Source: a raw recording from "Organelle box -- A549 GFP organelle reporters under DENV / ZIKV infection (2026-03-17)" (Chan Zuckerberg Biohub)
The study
Live A549 human lung adenocarcinoma cells, each well carrying one GFP-tagged organelle marker, were imaged in 3D every 6 h on a spinning-disk confocal under four conditions: two uninfected replicate wells, Dengue-virus-infected and Zika-virus-infected. The collection lets a marker be compared between conditions over time.

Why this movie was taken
It is one uninfected control field (well A1), one of 18 control fields for this marker; 9 Dengue and 8 Zika fields share its layout and fixed contrast. Left panel: GFP-tagged NPM1, a nucleolus marker, as a maximum projection that may not span the whole cell depth, shown with gamma 0.7; the brightest parts can saturate. Right panel: label-free phase of the same field, one plane, reconstructed from brightfield. Scale 0.353 µm per pixel. There are only 5 frames, at 0, 6, 12, 18 and 24 h after the first; cells can move, divide or detach unseen between them. No virus was added to this well; in infected wells filming began a few hours after virus addition, dose not given. Bleaching, drift and focus are uncorrected. Fields of one well may overlap and are not independent replicates. The field was not chosen for what it shows and may be uneventful.

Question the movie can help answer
What do the NPM1 signal, the nuclei and the cells look like over 24 h without virus, as a baseline for the infected wells?

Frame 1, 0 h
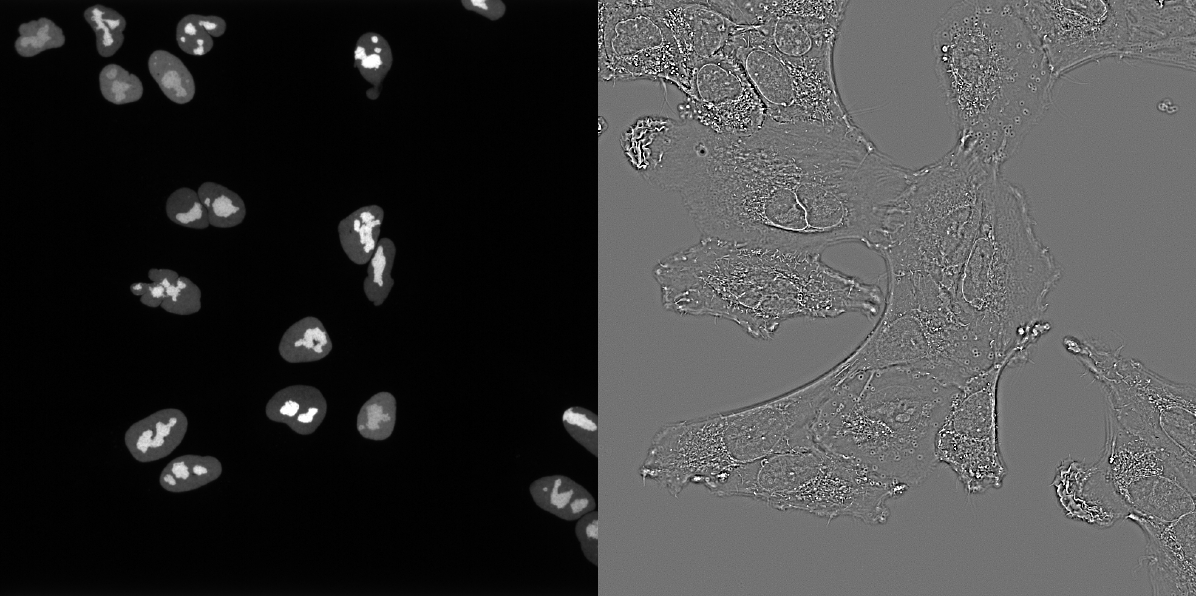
These A549 cells are in interphase and keep most of their NPM1 in nucleoli, where ribosomes are built. Known from other work, NPM1 forms pentamers that condense with rRNA and ribosomal proteins into the outer granular layer [PMC5827731], where late pre-ribosome assembly takes place, while exchanging constantly with a nucleoplasmic pool. Nucleolar shape therefore tends to follow ribosome production: active nucleoli are large and irregular, those with blocked rRNA transcription shrink and round up [PMC10513380], stress releases NPM1 into the nucleoplasm, and mitosis disperses them. The infected wells ask whether Dengue or Zika disturbs this arrangement; this well shows how much it varies without virus.

At the start, nearly all nuclei hold one to a few lobed, NPM1-rich nucleoli within a dimmer nucleoplasm, and the cytoplasm is dark, which fits active ribosome production. Cells divide NPM1 unequally between the two pools: in most, nucleoli are about five times brighter than nucleoplasm, but in four only about twice, with dimmer nucleoli and also a brighter nucleoplasm. Unequal tagged-protein levels alone would not do that, so NPM1 retention in nucleoli probably differs too. No mitotic cell is evident. The cells spread in subconfluent islands with ruffled free margins, leaving room to migrate and divide.

Irregular nuclei already exist without virus: one is deeply lobed, another carries a small bud beside compact, rounder nucleoli, and two abutting nuclei seem to share one broad cell, probably binucleate. Such shapes alone cannot be read as infection damage.

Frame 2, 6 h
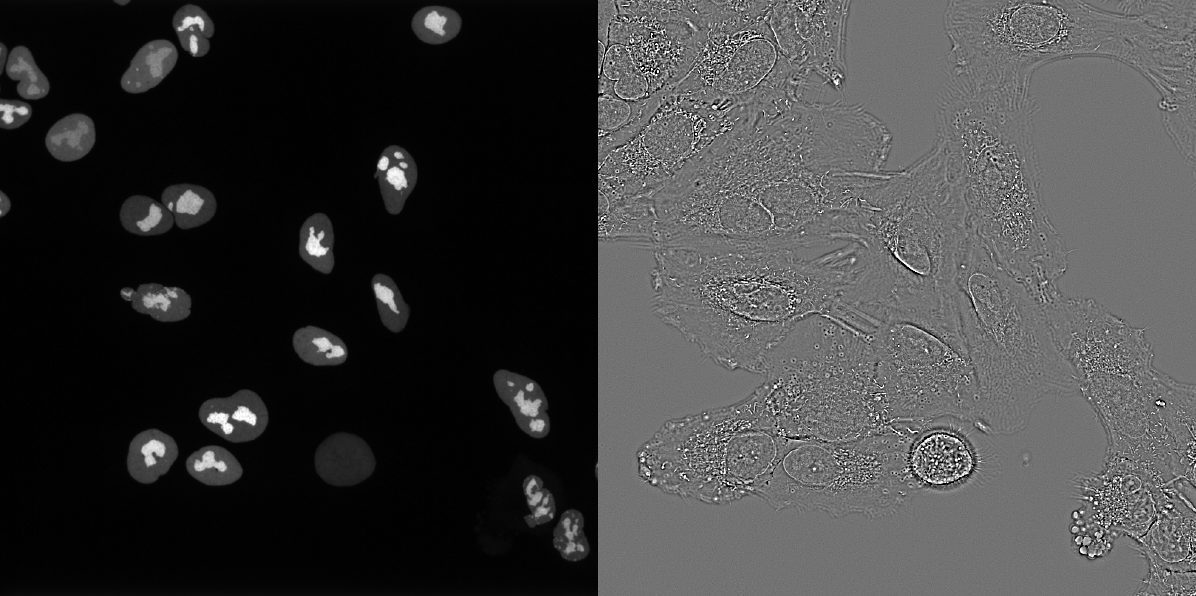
One cell has entered mitosis and dismantled its nucleoli: it has rounded up on retraction fibres, and faint, even NPM1 fills its whole volume. Known from other work, Cdk1 shuts down rRNA transcription [PMC4449194], and phosphorylated NPM1 detaches from the nucleolus [PMC11312075]. Its likely precursor is a nearby nucleus with low-contrast nucleoli at 0 h, whose NPM1 content was ordinary. The mean signal has fallen about fourfold, roughly what spreading a nuclear pool through a rounded cell 17 µm wide would give, so dilution explains the faintness without NPM1 loss.

The interphase cells keep large, lobed nucleoli, so ribosome production probably continues while they migrate and close gaps between islands. The paired nuclei moved together with their nucleolar pattern nearly unchanged, strengthening the binucleate reading. The lobed nucleus retains its NPM1-containing satellite, now more distinct. The budded nucleus has probably migrated inward and now tapers.

A second division has probably just ended at the lower island: two small neighbouring nuclei hold many nucleolar fragments and dots, and one lies in a blebbing cell whose cytoplasm and blebs still carry faint NPM1. Incomplete re-import after mitosis would explain all of this; stress is less likely but not excluded.

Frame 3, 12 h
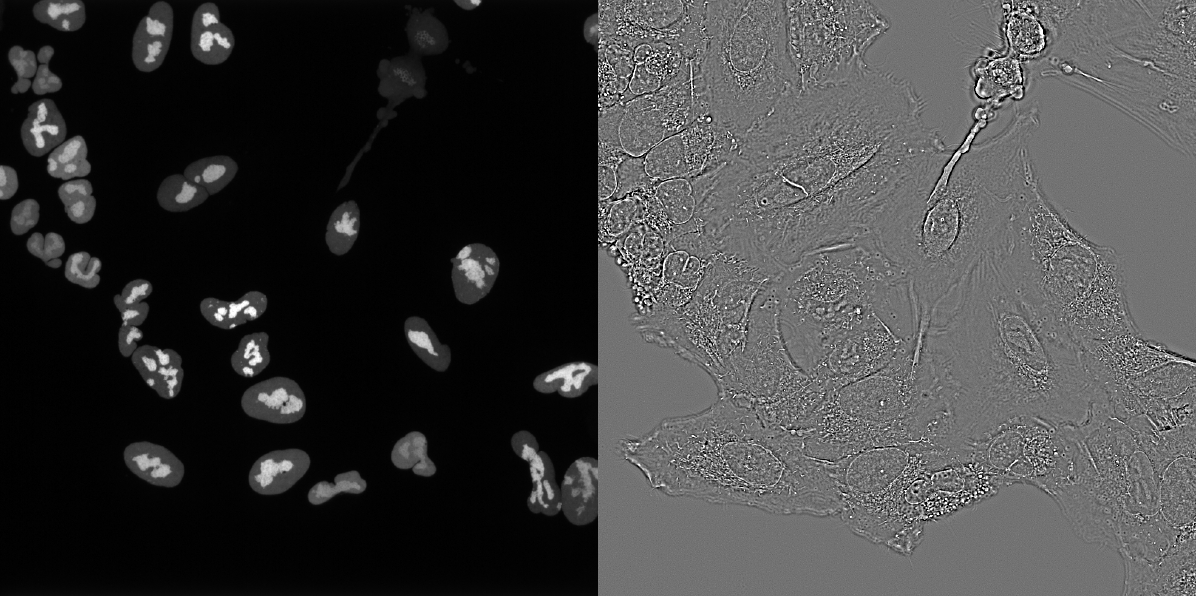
Another cell is dividing now: near the top, two rounded, blebbing cells are still joined, and each holds a compact mass of fine NPM1 granules, about three times brighter than the NPM1 spread through its cytoplasm. This fits late anaphase or telophase, with NPM1 coating the separated chromosomes; in other human cells it joins the layer around mitotic chromosomes [PMC4032110]. The long tether is probably a retraction fibre. Matched granular masses in joined sisters argue against death.

The earlier mitotic cell has probably divided and rebuilt its nucleoli: in its place sit two small, lobed nuclei with soft, low-contrast nucleoli. Both outshine the diffuse mitotic signal, as expected when re-import concentrates a dispersed pool. Rebuilding depends on rRNA transcription in other cells [PMC10513380]. Two adjacent nuclei with bright, fragmented nucleoli may be another recent pair, perhaps from the broad two-nucleolus nucleus now missing.

A crowd of compact cells now lines the left side, by immigration, division or both, and blebs where it meets free space. Most have often multilobed nuclei with dim nucleoli in a brighter nucleoplasm, the low-contrast pattern already seen in a few cells. Paired nuclei again moved as a unit, and what is probably the budded nucleus has lost its taper, so that shape may be reversible.

At the lower island, the blebs are gone and cells are spread, favouring mitotic exit there.

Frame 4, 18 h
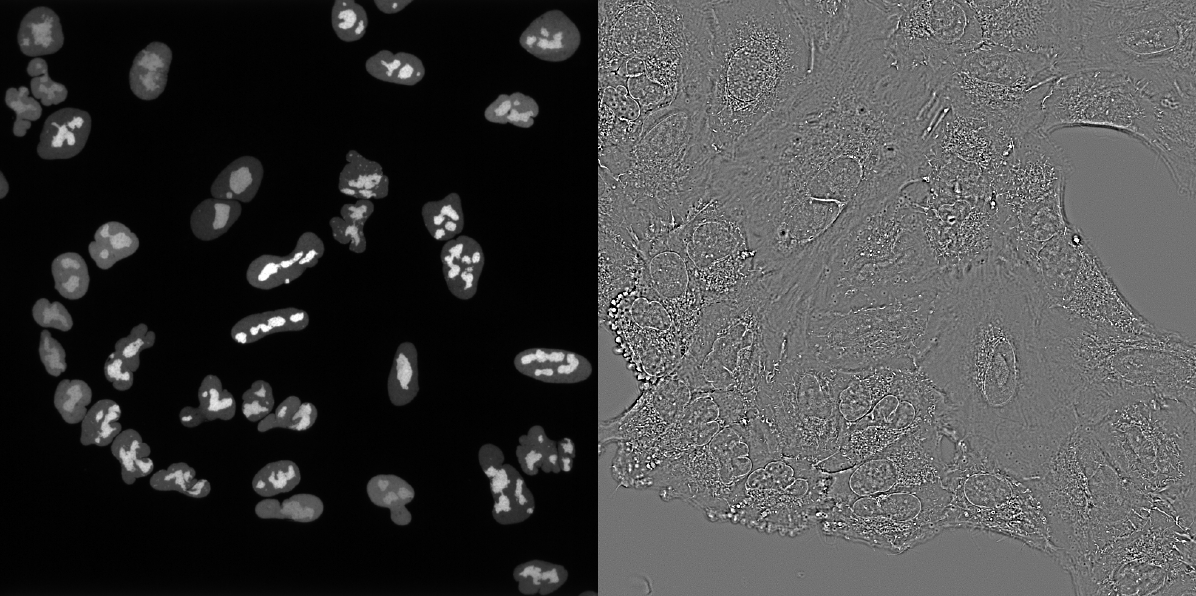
The population has probably gone through several more divisions, most clearly at the lower left, where large oval nuclei with strong nucleoli have given way to about twice as many smaller, lobed nuclei of the same type. The left front, mostly low-contrast nuclei, could not easily have supplied them, though identities were lost. Immigration probably contributes too: compact, low-contrast cells have spread down the left free margin into a curved front.

The bright, fragmented pair from 12 h probably persists as two elongated nuclei with several intense nucleoli strung along their length. Their matching brightness strengthens the daughter-pair reading, as sisters would inherit similar NPM1 pools. On the right, two neighbours with many separate nucleoli may be new daughters of the large nucleus formerly there. The 6 h mitotic cell's probable daughters still hold low-contrast nucleoli.

The telophase pair has gone from its place, and no rounded cells remain there, so its daughters have probably spread. Two compact, lobed nuclei sprinkled with small NPM1 dots now lie where the tether had pointed; they could be those daughters, or those of the nucleus that sat beside it.

The binucleate cell's nuclei rotated together, each keeping a main nucleolus. Blebs line the left and lower margins beside many lobed nuclei, which would fit cells respreading after mitosis. Strong lobing without virus is now common, so the baseline for nuclear shape is broad.

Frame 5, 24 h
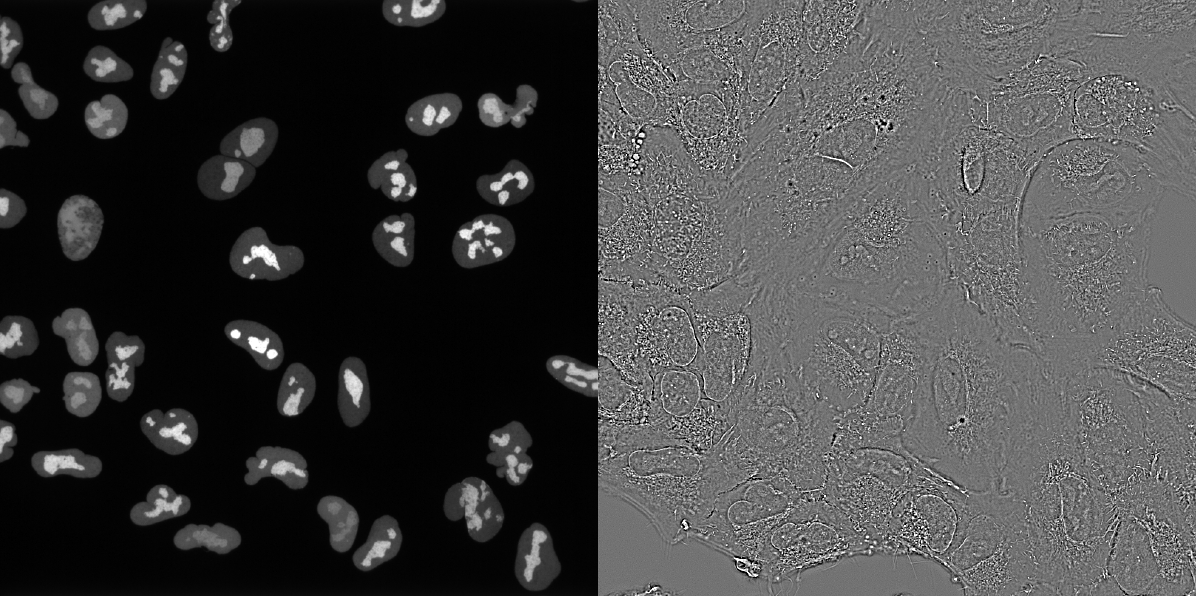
One cell on the left is probably entering mitosis: its nucleus, among the largest at about 280 µm², holds mottled NPM1 instead of distinct nucleoli, with darker patches that could be condensing chromatin. Low contrast alone would not show this, since several interphase nuclei share it; the loss of nucleolar outlines does. The cell has not clearly rounded up, so prophase fits, but nucleolar stress cannot be excluded from one time point.

The probable bright sister nuclei have consolidated their strings of nucleoli, one into a main irregular body with small satellites, the other into three bodies, two of them rounded. Liquid-like fusion after division would explain this, with rounding by surface tension, so a few round nucleoli need not mean blocked rRNA transcription.

The cells have spread until little free space remains. The lower margin no longer blebs, and the blebbing left edge has filled in or moved out of view, so its blebs cannot be followed. Several lower nuclei now look smoother, suggesting that lobing partly relaxes as cells spread, though cell identities are uncertain there. The binucleate pair persists. Without virus, nearly all cells thus keep nucleolar NPM1 through 24 h despite varied nuclear shapes.

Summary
NPM1 condenses with pre-ribosomal RNA and proteins in the nucleolar granular layer, so its pattern usually reflects ribosome assembly and the cell cycle (known from other work). At 0 h about 20 nuclei lay in subconfluent islands, nearly all with lobed, NPM1-rich nucleoli and a dark cytoplasm. At 6 h one rounded mitotic cell had dispersed its NPM1 throughout its volume, and another cell had probably just divided. By 12 h two small nuclei with re-formed nucleoli occupied the mitotic cell's place, so it had probably divided. A further pair was then in late anaphase or telophase, with granular NPM1 on its separated chromosomes; it had left its place by 18 h, probably by spreading. Compact cells with low-contrast, often lobed nuclei formed a front along the left by 12 to 18 h. A probable sister pair carried strings of nucleoli at 18 h and fewer, larger bodies at 24 h. By then about 40 nuclei were in view, through division and immigration in unknown proportion, and cells had closed most gaps. One cell at 24 h showed mottled NPM1, possibly prophase.

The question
The movie answers this partly. All five frames show the baseline: interphase NPM1 stays mainly nucleolar, while nucleoli vary from compact to lobed to fragmented. Most nuclei have nucleoli four to five times brighter than the nucleoplasm, but a minority, present at every time point and also in two other control fields, reach only about twice, with dimmer nucleoli and a brighter nucleoplasm. Partial nucleoplasmic NPM1 is therefore not by itself a viral effect. Nuclei are often lobed, most strikingly at 12 and 18 h, and margins can bleb (6, 12 and 18 h). NPM1 fills the cell in mitosis at 6 h and in the telophase pair at 12 h, with a fainter cytoplasmic signal in a probably just-divided cell at 6 h. None of these features alone would indicate infection. One field at 6 h intervals cannot give rates of division or death, well-to-well variation, or reliable brightness trends. No infected cell appears here, so no viral effect can be judged.

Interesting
1. The paired nuclei of one apparently binucleate cell stayed together through all five frames, turning as a unit by about 50° up to 18 h, without visible mitosis. Failed cytokinesis followed by cell-cycle arrest could explain this. I am fairly sure of the pairing, but unsure of arrest, since 24 h is short. Membrane labelling, a FUCCI reporter and longer filming would test both.

2. Lobed nuclei were common in compact cells at 12 and 18 h, and several lower nuclei looked smoother once cells had spread at 24 h. Incomplete nuclear reshaping after mitosis, or crowding, could fold the envelope; in other cells, nuclear blebs typically form within 12 h of mitotic exit [PMC13761373]. Confidence is low to moderate because identities were lost. Tracking a lamin marker every few minutes, with cells confined or released on micropatterns, would separate these causes.

3. The probable sisters turned linear strings of nucleoli into fewer bodies, one sister retaining rounded ones. Fusion could explain this, perhaps with the elongated nucleus first constraining the arrangement. Confidence is moderate for consolidation, low for its mechanism, because rotation can hide bodies in projection. Fast 3D imaging would reveal fusion; rRNA labelling would show whether the round nucleoli still transcribe.

